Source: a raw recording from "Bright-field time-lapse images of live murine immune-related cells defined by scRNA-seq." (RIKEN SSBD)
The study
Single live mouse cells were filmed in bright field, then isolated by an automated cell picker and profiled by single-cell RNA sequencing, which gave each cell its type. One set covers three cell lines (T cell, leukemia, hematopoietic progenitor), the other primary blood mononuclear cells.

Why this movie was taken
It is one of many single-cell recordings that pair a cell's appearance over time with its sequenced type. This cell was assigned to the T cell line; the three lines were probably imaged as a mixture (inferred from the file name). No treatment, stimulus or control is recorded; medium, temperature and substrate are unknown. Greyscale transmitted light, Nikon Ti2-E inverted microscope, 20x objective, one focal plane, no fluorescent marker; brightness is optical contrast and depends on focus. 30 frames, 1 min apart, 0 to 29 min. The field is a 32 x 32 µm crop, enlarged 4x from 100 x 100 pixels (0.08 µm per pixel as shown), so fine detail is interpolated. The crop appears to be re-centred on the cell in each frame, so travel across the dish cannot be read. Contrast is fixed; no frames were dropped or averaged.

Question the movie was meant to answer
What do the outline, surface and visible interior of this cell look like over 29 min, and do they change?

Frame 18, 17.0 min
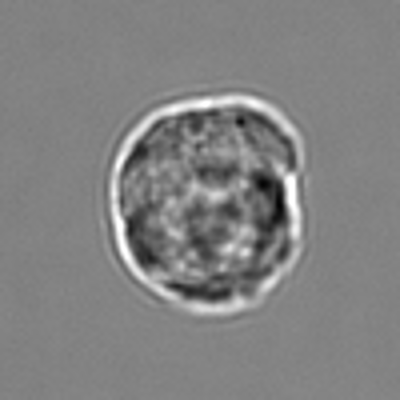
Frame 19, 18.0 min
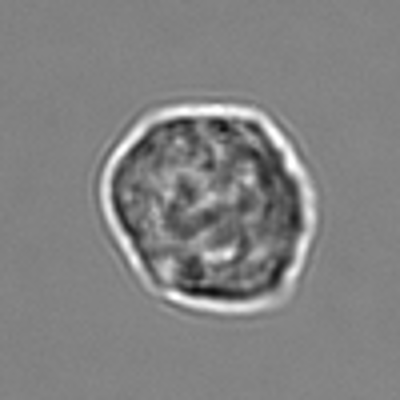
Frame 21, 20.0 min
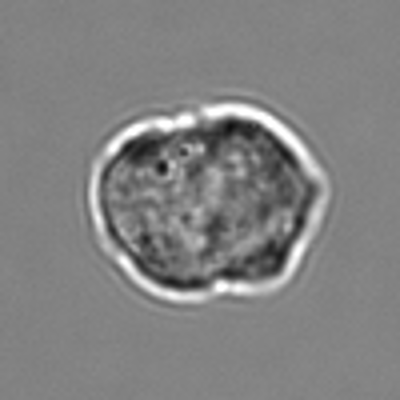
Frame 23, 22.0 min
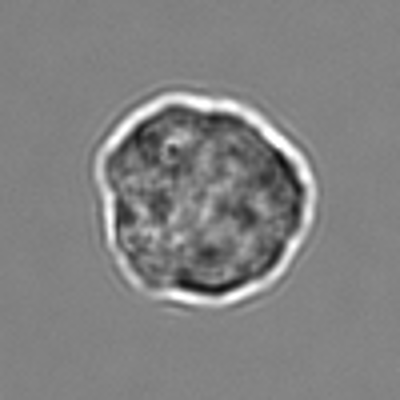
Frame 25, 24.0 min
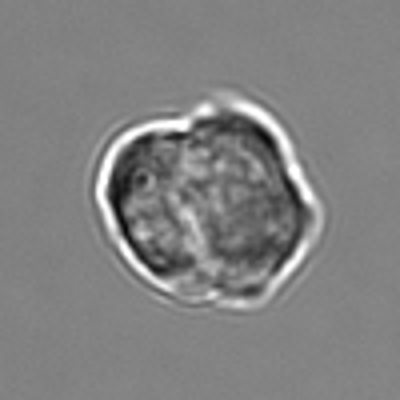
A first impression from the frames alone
The notches may be one long-lived cortical hinge that turns with the cell and opens and closes. Seen in frames: the notes treat the step at 17 min, the notch at 18, the kink at 19, the beaded notch at 20, the dips at 23 and 25 and the deep indents at 24 and 28 min as separate passing events. By eye, each lies at a similar bearing from the compact spots, roughly 30-60 degrees back along the turn, although both move through a large angle. The contour is smooth there at 21 and barely kinked at 22 min. The sharp notch at 11 min may lie at a similar bearing. Inference: contraction may be biased to one material site, such as the boundary between a large nucleus and an organelle-rich pocket, or a hidden polarity axis in a cell with no visible front. The three two-sided pinches would then be one hinge deepening repeatedly, with only the opposite notch varying. Caution: the margin has many notches, several fall elsewhere (14, 26 beside the spots, 29 min), and choosing the matching one could create the pattern.

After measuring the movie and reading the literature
T cell dents: one moving hinge not shown
A rounded mouse T cell dents its edge repeatedly; at most 5 of the 16 dents measured between 17 and 28 minutes sit at the proposed place beside two small internal spots and none of the 7 measured at other times does, so a single hinge turning with the cell is not shown, although one movie is too little to rule out a weak one.

In one rounded T-line cell, the first reader saw one hinge turning with a pair of compact spots. The tests that this needs were failed, weak or impossible. In the nine frames with spots that were not used to form the idea, 0 show a dent in the claimed band (chance 0.69). Once offset and time window may vary, the match is ordinary (p=0.27-0.68), but that scan found even a simulated half-open hinge in only 3 of 40 runs. Interior texture did not confirm that the cell turns with the spots at 16-25 min. No other movie has a tracked spot frame.

What is seen: outlines traced in 30 frames give 16 dents of at least 0.16 µm at 17-28 min. At most 5 lie 30-60° behind the spots, 4 lie on their other side and 7 elsewhere; none of 7 dents in the other scored frames is in the band. Three of 31 dents are followed within 15° a minute later, as chance gives (2.5), whereas plate16_59 shows lasting concavities (19 of 54, chance 9.1).

What speaks for the hinge: in its own window and band, dents are deeper than in rotated outlines (p=0.004-0.024; curvature p=0.001-0.014), and the shape correlation over one minute is a little higher in the spot frame. A hinge that opens and closes need not persist between one-minute frames. The sharp 11 min dent cannot be scored because the spots are not identified then.

The best account, about 63%, is short-lived deformation with matching dents picked by eye. A second, about 22%, is that the spot-bearing side is set off as a lobe, with dents on both flanks (17-28 min p=0.003 or less, but post hoc, and p=0.9 in held-out frames). A single hinge keeps about 10%. Plate6_41 makes similar dents with no persistence (11 of 59, chance 9.8). Cause is untested: nothing labels membrane, nucleus, actin or myosin, and the claim covers this cell only.

Imaging could contribute. No frames were averaged, and the outline is re-centred in analysis, so cropping is unlikely to create the pattern. But it is one focal plane at one-minute sampling, enlarged from 0.32 µm pixels: dents above or below focus, cell roll, and half-pixel depths could make dents seem to open and close.

Nearest opened work is PMC3305346 on transient curvature in non-adherent Dictyostelium. A turning hinge was not found in print, and is not established here. The record is silent and no source paper was found.

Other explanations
(1) The spot-bearing part is set off as a lobe, with dents on both flanks: about 22%. For: both flanks in 17-28 min, p=0.003 (v1) and <0.001 (v2); 9 of 16 dents (v2; one of them at +29.6°, shown as 30) lie on the two flanks, including the deepest of the movie (9.5 px at 26 min); plate6_41 shows two-sided pinches by eye. Against: the pattern was noticed after looking; held-out frames give 0.60 vs 1.00 px, p=0.90-0.91; an automated texture pole shows no relation to dents (p=0.93 main, 0.48 plate16_59, 0.86 plate6_41), though that pole is noisy.

(2) One material hinge turning with the cell: about 10%. For: p=0.001-0.024 at the stated band. Against: 11 of 16 dents in the window and 7 of 7 outside lie elsewhere (v2); 0 of 9 held-out frames; outline smooth or nearly so in the band at 21, 22, 25 and 26 min.

(3) A lab-fixed site, e.g. a substrate contact: about 5%. 17-28 min p=0.41; scans p=0.18-0.57 except one of six at p=0.025 (curvature, bearing 165°, 6-23 min), uncorrected for six scans.

(4) Spots not a frame for the cortex (organelle drift, or roll out of plane). Compatible with the best explanation and with rival 1. From 16 to 25 min interior correlation peaks are 0.12-0.22 and mostly disagree with the spot step; a synthetic 20° turn is recovered. Before 16 min and after 25 min agreement is better (often within 10-15°).

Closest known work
Nearest opened: PMC3305346, Dictyostelium. Non-adherent cells carry travelling curvature waves; non-adherent myosin II null cells show transient protrusive patches not confined to one region. Same: transient curvature on non-adherent cells. Differs: amoeba, 4 s sampling, convex peaks, no fixed hinge.

PMC10778383 (opened): blebbing biased to edges poor in vimentin filaments. Same: internal structure biases the margin. Differs: labelled, mostly adherent fibroblast-type cells; protrusions, not dents.

PMC5532237 (opened): bleb sites predicted from contour geometry, favouring concave regions. Differs: migrating Dictyostelium, not a material site.

PMC9337749 (opened): review of bleb positioning; no turning hinge in the passages read.

PMC7028084 (opened): transient blebs in Arp3-reduced primary T cells. Differs: knockdown, migration.

PMC4328143 (abstract only): stable-bleb cells with a persistent polarized shape.

Left as new: only the idea of a dent site recurring at a fixed bearing from organelles in a rounded T cell. It was not found in the searches and is not established here.

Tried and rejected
Threshold segmentation failed on the broken rim, replaced by path tracing. Interior cross-correlation as a rotation measure: mostly unreliable at 16-25 min. Texture pole: median step 68° in main. Constant-rate site fit: scores 2.22-2.39 at +18, +19, -19 and -8°/min, none near the spots' 10°/min, so it neither singles out nor excludes such a site. An earlier reading that plate14_81's persistence came only from outlines merged with its neighbour is withdrawn: it remains in 22 unmerged frames, probably from the contact (inferred). Drifting-track and selection-corrected scan are kept but down-weighted for low power. Outlines of plate16_59 and plate13_43 cut off some faint protrusions, so their counts are rough.

